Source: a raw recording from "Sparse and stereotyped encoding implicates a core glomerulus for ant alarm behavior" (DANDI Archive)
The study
The authors image odour-evoked calcium signals in the antennal lobe, the brain's first smell centre, of living clonal raider ants (Ooceraea biroi). They ask how alarm pheromones are represented across glomeruli and how alike this is between individuals.

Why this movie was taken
It is one of many recordings, from the unilateral alarm pheromone series, in which ants were given alarm pheromones or paraffin oil as control; it was not chosen for what it shows. A worker 98-104 days into adulthood (ObirOrco-QF2, 15xQUAS-GCaMP6s, ie1-DsRed) received 12% 6-methyl-5-hepten-2-one from 2.3 to 7.3 s. GCaMP6s in olfactory sensory neuron axons brightens as calcium rises. Right antennal lobe; up is lateral and right is anterior, though the picture may be rotated or mirrored. Left panel: fluorescence, dim planes brightened. Right panel: largest dF/F among planes against the first two volumes, black (0% or less) to white (+159%); falls are not shown. Two-photon, 40 volumes about 1.2 s apart, 0 to 47.18 s; 0.385 µm per pixel. Each frame is a maximum projection of 8 of 33 planes (15 µm apart, 35-140 µm deep), so depth is lost. Sideways shifts were corrected per plane; depth drift and bleaching were not. Movement or drift can cause speckle, patches or bright edges at right.

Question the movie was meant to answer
Does calcium in the sensory axons of the antennal lobe change around this odour, and if so where, when and for how long?

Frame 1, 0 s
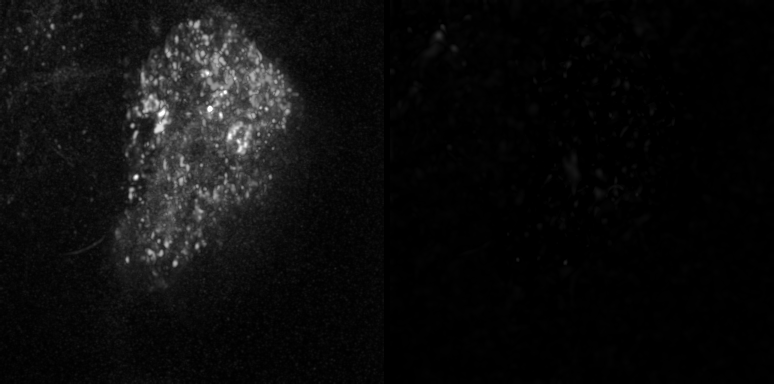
The olfactory sensory neurons are at rest, in clean air, before the odour arrives at 2.3 s. Their cell bodies sit in the antenna; what lies here is their axon terminals in the right antennal lobe, where GCaMP6s is expressed under Orco control. In insects generally, neurons expressing the same receptor converge on one glomerulus, and the clonal raider ant has roughly 500 of these, reflecting its large odorant receptor family. Odour binding to receptor-Orco channels depolarises the neuron, spikes travel to the terminals, and voltage-gated calcium entry there triggers transmitter release onto projection neurons and local interneurons, which are unlabelled here.

The resting GCaMP6s signal outlines the lobe as a dense, granular neuropil of axon terminals and small puncta, with a few brighter clusters. These probably reflect differences in indicator level, axon density or resting calcium rather than evoked activity; with depths merged, individual glomeruli are hard to separate. The dF/F map is nearly dark, with only faint scattered specks, as it must be, since this volume is part of the baseline.

The test is whether 6-methyl-5-hepten-2-one, an alarm pheromone, recruits a few glomeruli or many, and how long their calcium stays raised.

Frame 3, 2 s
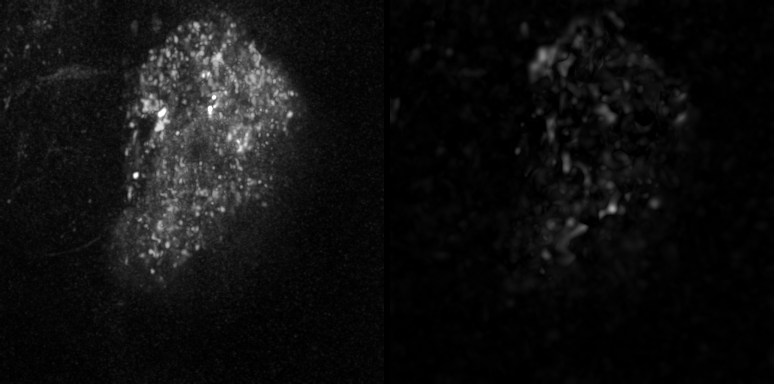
The sensory axons show no clear odour response yet; the lobe itself has probably moved. This volume starts at about 2.4 s, right at valve opening, when odour has barely had time to reach the antenna. Receptor current, spikes and GCaMP6s's own rise should add some further delay.

The dF/F map now has weak patches and streaks across the lobe, strongest at its lateral edge and in its medial part. They are fragmented and often edge-like rather than filling rounded glomeruli. In the raw fluorescence, puncta are rearranged or smeared, the resting bright clusters have not brightened overall, and thin fibres outside the lobe change in visibility. Muscle contraction or brain pulsation shifting the tissue in depth would do this. This is also the first volume outside the baseline, so some rise in speckle is expected.

An early calcium rise in the more compact lateral patch remains possible. If it is real, it should strengthen in place while odour flows.

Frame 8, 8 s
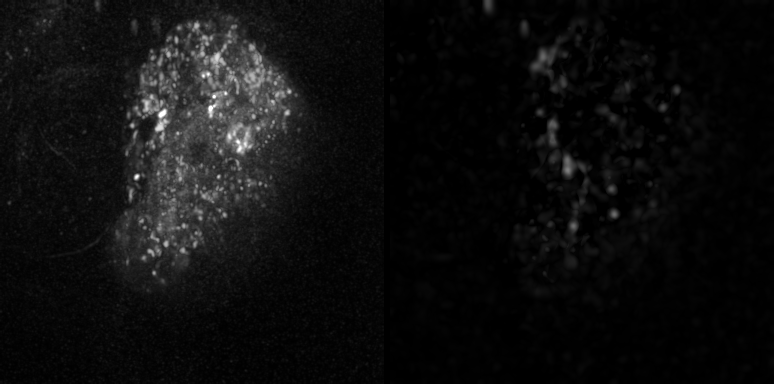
The sensory axons show no clear, glomerulus-shaped calcium rise while 6-methyl-5-hepten-2-one flows, nor about one second after it stops. The lateral patch only partly fits the test set earlier: it dims at 4 s, recovers to be slightly stronger at odour offset (about 35% dF/F at 7 s, against 29% at onset), then falls back to about 20% one volume later. A small structure outside the neuropil waxes and wanes too, so tissue movement probably feeds this patch, although a weak odour response there is not excluded. Narrow streaks along the posterior edge and small medial spots fade and return between volumes.

Axon terminals driven by a steady odour would be expected to build or hold calcium across several volumes, because GCaMP6s decays slowly. Flicker this fast in narrow shapes fits tissue moving back and forth in depth.

The ring-like anterior cluster dims by about a tenth during the odour, then regains its resting fluorescence at 7 to 8 s while the neuropil around it dims slightly. Its dF/F is still only a few per cent, so this could be tissue settling back or the very start of a rise.

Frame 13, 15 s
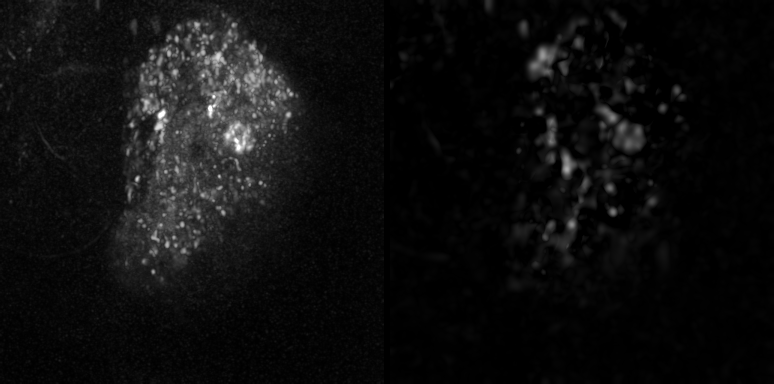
The sensory axons of one compact anterior glomerulus now probably raise their calcium and keep it raised. The ring-like cluster is faint in dF/F at 10 s (about 10%), then fills in as a rounded patch and holds at about 30 to 35% from 12 to 15 s. Its fluorescence climbs about 15% above rest while the neuropil around it dims by about 10%, so bleaching or a general brightness change does not explain it. Its internal pattern of bright spots stays nearly the same as it brightens, as expected if the same terminals gain calcium rather than a new slice coming into view.

A filled, glomerulus-sized shape that builds over several volumes fits neurons sharing one receptor. The short patch on its posterolateral side returns too, but it was already as strong at 2 and 6 s, so it is not a new recruit. The lateral patch and posterior streaks keep vanishing and returning.

The clear rise comes about 4 s after the valve closed, much later than spike conduction would explain. Other recordings make an odour response more plausible: in two other ants given this odour, a glomerulus in a similar place also rose slowly and stayed raised, in one of them starting only after the valve closed. Slow arrival or clearance of odour at the receptors could cause the delay. Slow depth drift may still add to the signal.

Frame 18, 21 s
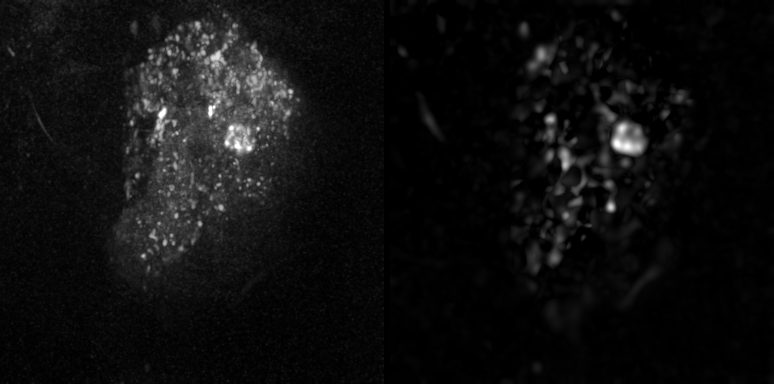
The anterior glomerulus keeps gaining signal about 13 s after the valve closed, when calcium left over from a 5 s odour pulse should be falling. Its dF/F climbs to about 75% at 17 s, dips, and is strongest at 21 s at about 85%, while the raw cluster also brightens. It stays raised at 16 s, when the posterior streaks nearly vanish but a medial streak is bright, and at 19 s, when both nearly vanish. The fast motion driving those streaks therefore does not explain it.

If this is calcium, the terminals must still be driven, perhaps by odour lingering around the antenna or bound in the sensilla. Slow depth drift probably contributes as well: fibres outside the lobe show dF/F, and over these volumes the brightest spots within the glomerulus shift, as if a slightly different slice were now being sampled. The patch beside it does not build in parallel, giving no sign of wider recruitment.

Persistence alone cannot decide between the two, because this odour gives long-lasting rises in a similarly placed glomerulus in other ants. In this same ant, the glomerulus did not rise in a trial with another alarm pheromone, 4-methyl-3-heptanol at a lower dose, which also argues for an odour-linked signal.

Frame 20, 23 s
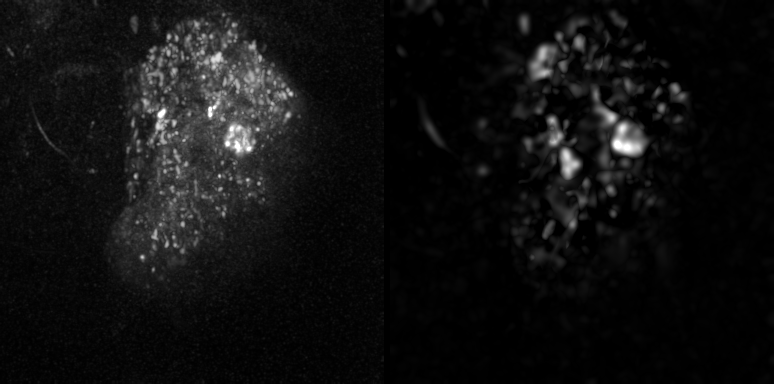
The anterior glomerulus holds its raised signal about 16 s after the valve closed, with neither the decline expected of a fading odour response nor a clear further climb. Little changes from 21 to 22 s. Then, within one volume, several separate patches strengthen: the lateral patch fills into a rounded shape, a compact patch appears posterior to the anterior glomerulus, and the short patch beside that glomerulus brightens, so it is no longer lagging as I noted at 21 s.

Sensory axons of different receptor classes could rise together if the antenna met odour again or the ant's state changed presynaptic inhibition. The tissue more likely moved: in the same volume the puncta rearrange, the fibre posterior to the lobe shows more of its length, and the one beyond its anteromedial edge disappears. These patches therefore need to persist once the lobe settles before they count as recruited glomeruli.

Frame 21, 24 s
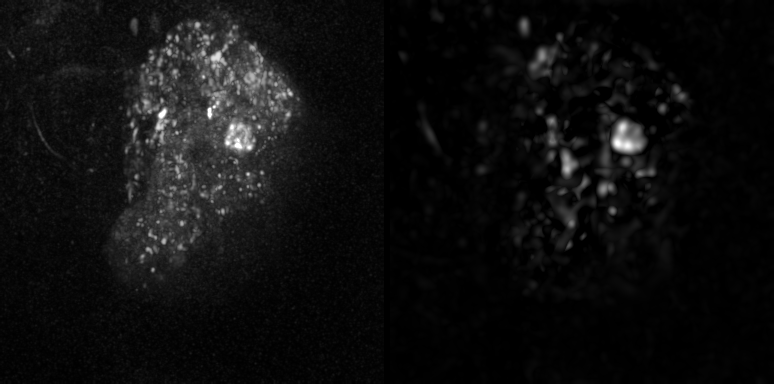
The sensory axons of the anterior glomerulus keep their raised signal about 17 s after the valve closed, while most of the patches that rose with it at 23 s fail the persistence test. Within one volume the short patch beside it almost disappears and the lateral patch dims and breaks up. The compact posterior patch shrinks and weakens but remains. Loss this quick and uneven, with puncta rearranging again and small new spots appearing medial to the glomerulus, fits a brief tissue displacement better than recruitment of several receptor classes, although a short calcium transient cannot be excluded.

The anterior glomerulus behaves differently: its rounded outline and brightest internal spots are nearly unchanged across the same motion. Its raised signal is therefore not a product of this fast movement. Sustained terminal calcium probably explains most of it, since the rise began before its internal pattern changed much; a slow depth shift that samples this bright glomerulus better than at baseline could add to it.

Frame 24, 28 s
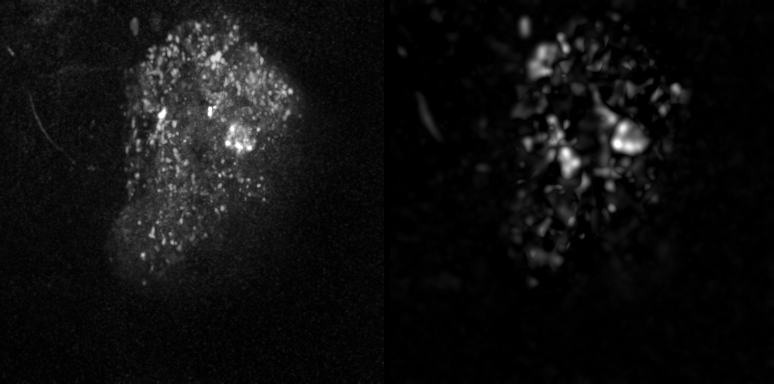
The sensory axons of the anterior glomerulus hold a plateau about 21 s after the valve closed, at roughly the level first reached at 21 to 23 s, while signal returns around them in a pattern that points mainly to tissue displacement. The posterolateral patch reappears at 25 s as a tapering streak touching the glomerulus, and is stronger at 27 and 28 s. The lateral patch fills in by 27 s and then eases slightly, and the compact posterior patch is strongest at 28 s. I was too quick to fail these patches at 24 s, since they recur in the same places and now last several volumes.

Recurrence could mean renewed terminal calcium in several glomeruli. However, a small structure outside the neuropil strengthens with them, irregular spots multiply across the lobe, puncta rearrange, and the anterior cluster loses its crisp ring outline in fluorescence. A depth shift, resampling fixed bright structures, probably explains most of this. The glomerulus's plateau is compatible with continued firing, because the same odour gives similarly long rises in a matching position in other ants, so lack of decline does not count against an odour response.

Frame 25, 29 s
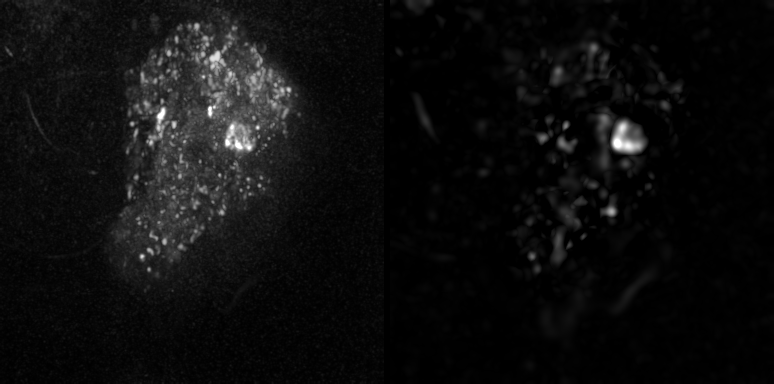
The sensory axons of the anterior glomerulus stay raised about 22 s after the valve closed, while the other patches collapse within one volume as the tissue shifts. The lateral patch nearly vanishes, the compact posterior patch shrinks to a faint remnant, and the posterolateral streak gives way to a dim band along the glomerulus's posterior side. The fibre beyond the anteromedial edge, lost when these patches rose at 23 s and absent at 28 s, is back. The patches thus seem to depend on tissue position, so their recurrence is weaker evidence for recruited glomeruli than I allowed at 28 s.

The glomerulus keeps its outline and brightest posteromedial spot through this shift, and its fluorescence regains a crisp rim. In honeybees, sensory terminals concentrate in the outer shell of each glomerulus, which could explain that rim. This stability argues against fast motion as the source, but cannot separate lasting terminal calcium from slow drift in depth.

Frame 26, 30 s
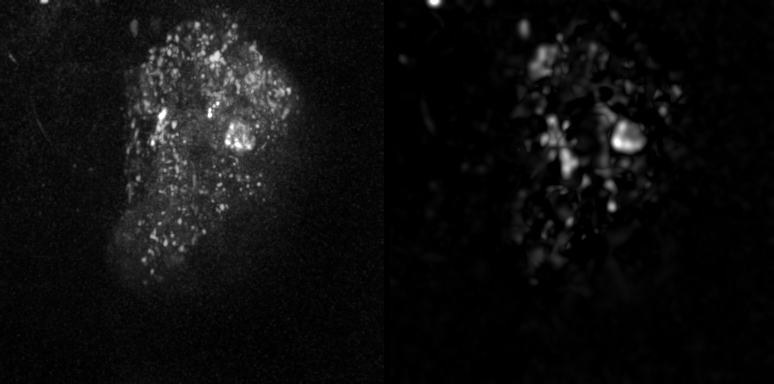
The sensory axons of the anterior glomerulus stay raised about 23 s after the valve closed, and the tissue around them shifts again. Their dF/F eases slightly, but the outline and brightest posteromedial spot persist, so this is too small to count as the decline a fading odour response should show.

Elsewhere the lateral patch refills within one volume, and posterior to the glomerulus small remnants become an elongated, broken patch beside a cluster that was already bright at rest, where slight displacement can create false dF/F. The fibre beyond the anteromedial edge disappears as these patches rise, as at 23 and 28 s. The posterior fibre fades too, and a bright structure appears well lateral to the lobe.

Changes outside the neuropil cannot be terminal calcium, so this repeated pairing strengthens the case that the patches follow tissue position. Movement evoking or accompanying real activity remains possible, but nothing here requires new glomeruli to be recruited.

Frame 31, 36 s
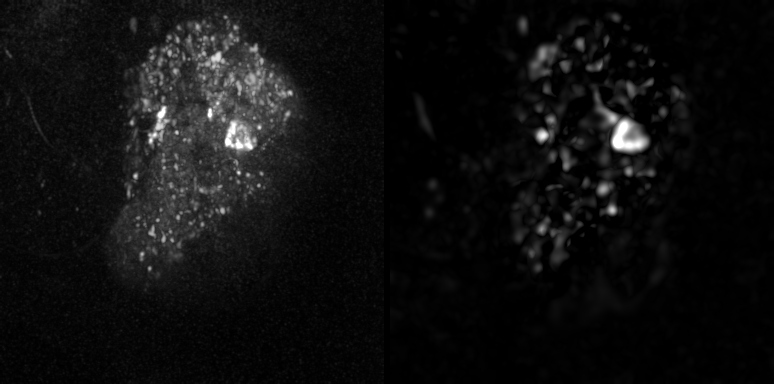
The sensory axons of the anterior glomerulus hold their plateau until 35 s and then jump in the present volume, about 29 s after the valve closed. Their dF/F stays between about 70 and 90% from 31 to 35 s and reaches about 107% now, the highest of the movie so far, concentrated along the posterior and medial rim around a dimmer core; the cluster brightens in fluorescence too. The tapering streak on its posterolateral side also persists. It could be an axon bundle entering the glomerulus, but its continuity with these terminals is unproven.

A burst of renewed spiking could raise terminal calcium this late, but a jump in one volume could equally be displacement bringing the terminal-rich rim into better view, since the fibre posterior to the lobe has also become clearer. This step need not share the cause of the earlier, slower rise.

The broken posterior patch fades, surges at 34 s and then mostly disappears, leaving one compact spot that has been bright since 31 s. The lateral patch dims strongly at 31 s, recovers by 34 s and eases again. The anteromedial fibre is visible at 35 s, yet faint again now although the posterior patch has shrunk, so its pairing with these patches is looser than I claimed at 30 s.

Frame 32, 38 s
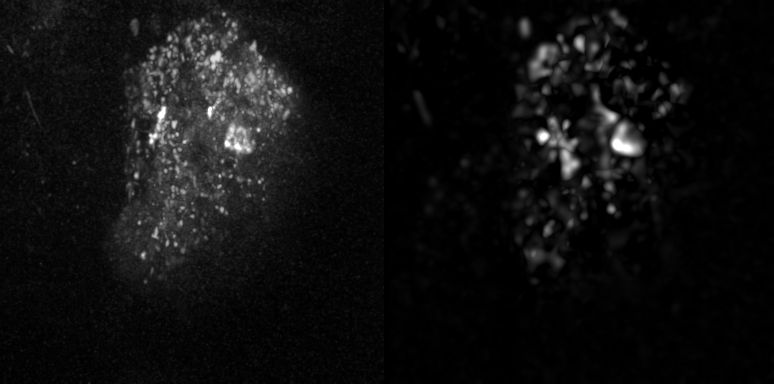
The sensory axons of the anterior glomerulus stay raised about 30 s after the valve closed, but the signal redistributes within them in a single volume. The lateral part of the posterior rim dims while the posteromedial rim stays bright, and the cluster looks slightly weaker in fluorescence. Terminals of neurons sharing a receptor would be expected to lose calcium more evenly, so this looks more like a slightly different slice of a patchy glomerulus than the start of a decline.

Posterior to it, the patch I saw shrink to one compact spot at 36 s expands again into several branching pieces, while that spot persists. The tapering streak holds and the lateral patch brightens modestly, with a dim centre that could be a glomerular shell. Several medial spots weaken at the same time, and the fibre posterior to the lobe appears shorter and shifted. Mixed gains and losses inside and outside the neuropil again favour tissue displacement, although terminal activity in the more persistent patches is not excluded.

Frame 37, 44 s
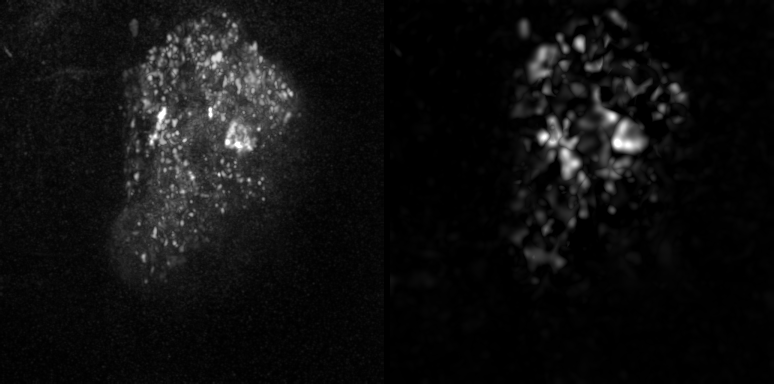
The sensory axons of the anterior glomerulus hold a plateau about 36 s after the valve closed. Their dF/F fluctuates between about 65 and 90% but shows no downward trend, and the posterior rim that dimmed at 38 s brightens again, so that dimming was not the start of a decline. GCaMP6s normally decays within seconds, so calcium could stay this high only if the neurons kept firing. Drive that outlasts the pulse this long would need odour held at the antenna or slow deactivation in this receptor class, and either fits the long rises seen with this odour in other ants.

Structures outside the neuropil still point to a depth change: the fibre posterior to the lobe fades by 41 s, while a different fibre appears posterolaterally and stays through 44 s. Drift therefore probably shapes the uneven pattern within the glomerulus, and part of its size.

The branching posterior patch and the tapering streak now persist across all these volumes, so the patches are less fleeting than I suggested at 29 s. The lateral patch still rises and falls. Resampled bright axons probably explain this persistence, though tonic activity cannot be excluded.

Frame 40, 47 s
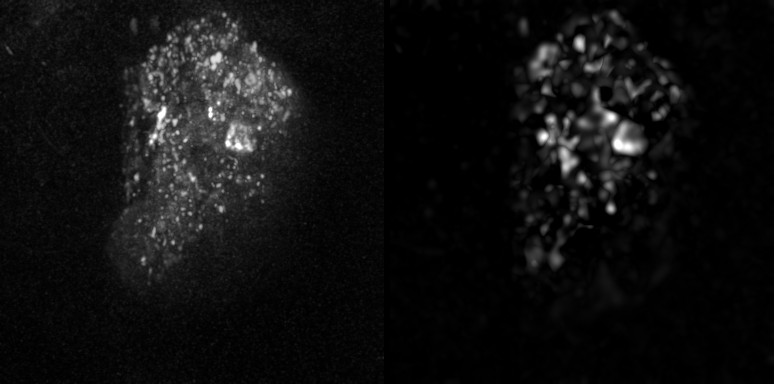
The sensory axons of the anterior glomerulus end the recording still raised, about 40 s after the valve closed, at about 75% dF/F. Their signal remains strongest along the posteromedial rim, with a dimmer anterolateral part, and no clear decline has begun. Fluorescence of the cluster is about 20% above rest while the neuropil around it is more than 10% below rest. Prolonged firing of one receptor class would hold calcium like this; a lasting shift in depth after the two baseline volumes would also leave a fixed, uneven offset, and probably adds to it.

The branching posterior patch and tapering streak also persist. The lateral patch dims at 46 s and refills one volume later, while a thin band appears briefly along the anterolateral edge and the posterolateral fibre fades, so the tissue is still moving.

Overall, 6-methyl-5-hepten-2-one is followed by a slow, lasting rise in one anterior glomerulus and no broad recruitment. A similarly placed glomerulus does the same in two other ants given this odour, and this glomerulus does not rise in this ant's trial with 4-methyl-3-heptanol, so a sparse odour response is more likely than drift alone. A repeat of this odour in the same ant gave only a weak, uneven rise, so the size remains uncertain. Weak responses, or falls in calcium, could be missed.

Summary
Olfactory sensory neurons carry odour signals from the antenna to the antennal lobe. Spikes open calcium channels in their axon terminals, driving transmitter release onto neurons that are unlabelled here, and GCaMP6s reports that calcium. At 0 s the terminals are at rest. From 2.3 to 7.3 s, while odour flows, only weak, flickering patches appear. One compact anterior glomerulus, already bright at rest, then rises faintly at 10 s, clearly by 12 to 15 s, and reaches a plateau of roughly 80% dF/F by 21 to 23 s. Apart from a one-volume peak at 36 s, it holds near that level to 47 s. Its fluorescence follows the same course while the neuropil around it slowly dims. A lateral patch, a posterior patch and a streak beside the glomerulus also recur, often changing within one volume as structures outside the lobe change too. Tissue displacement therefore probably explains most of those patches. The glomerulus is different: it ignores the fast motion, and it starts to brighten before its internal pattern changes much. It probably holds raised calcium for a long time, with slow drift adding to the signal and reshaping it later.

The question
Yes, probably, in one place. Calcium in the sensory axons of one anterior glomerulus rises from about 10 s, 2 to 3 s after the valve closed, builds for about 10 s, and is still raised at 47 s. No glomerulus-shaped rise is seen while odour flows, and broad recruitment is not seen, in keeping with the sparse alarm pheromone responses reported for this ant (PMC11265976). The late onset and missing recovery would suit drift, but other recordings of this dataset argue against drift alone: in two other ants given the same odour, a glomerulus in a similar position also rises slowly and stays raised, in one of them with little change in the tissue around it. In this ant's trial with 4-methyl-3-heptanol, at a lower dose, the glomerulus does not rise. Against this, a repeat of the same odour in this ant gave only a weak, uneven rise in an already bright glomerulus, and no paraffin-oil trial was compared. Weak responses, calcium falls and responses between displayed planes could be missed.

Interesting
The anterior glomerulus rises late and lasts while its neighbours fluctuate. With another ant and another alarm pheromone, 4-methyl-3-heptanone, a glomerulus rose during the pulse and was back to rest within about 20 s of its end, so neither the delay nor the persistence is general to these recordings. The slow course may belong to this odour, through slow arrival, lingering at the antenna or slow receptor deactivation. I have moderate confidence that it is an odour response and low confidence in the mechanism. Antennal recordings with measured odour concentration, beside paraffin-oil trials and a calcium-insensitive reference fluorophore, would test it.

At 36 s the signal concentrates around that glomerulus's posterior and medial rim, leaving a dimmer core; at 47 s it is still uneven. Sensory terminals lie mainly in the outer region of glomeruli in honeybees (PMC4148592), and the same may hold here, or a different slice may have come into view. I am fairly sure of the pattern, but not of its cause. Finely spaced structural stacks with a presynaptic marker would test it.

A tapering streak reaches the glomerulus's posterolateral side at 28 and 36 s and persists at 47 s. It could be its incoming axon bundle; confidence is low, because a patch in the same place was already present at 2 and 6 s, before the glomerulus rose, and overlapping depths can create apparent contact. Sparse labelling or tracing through single planes would show whether they connect.

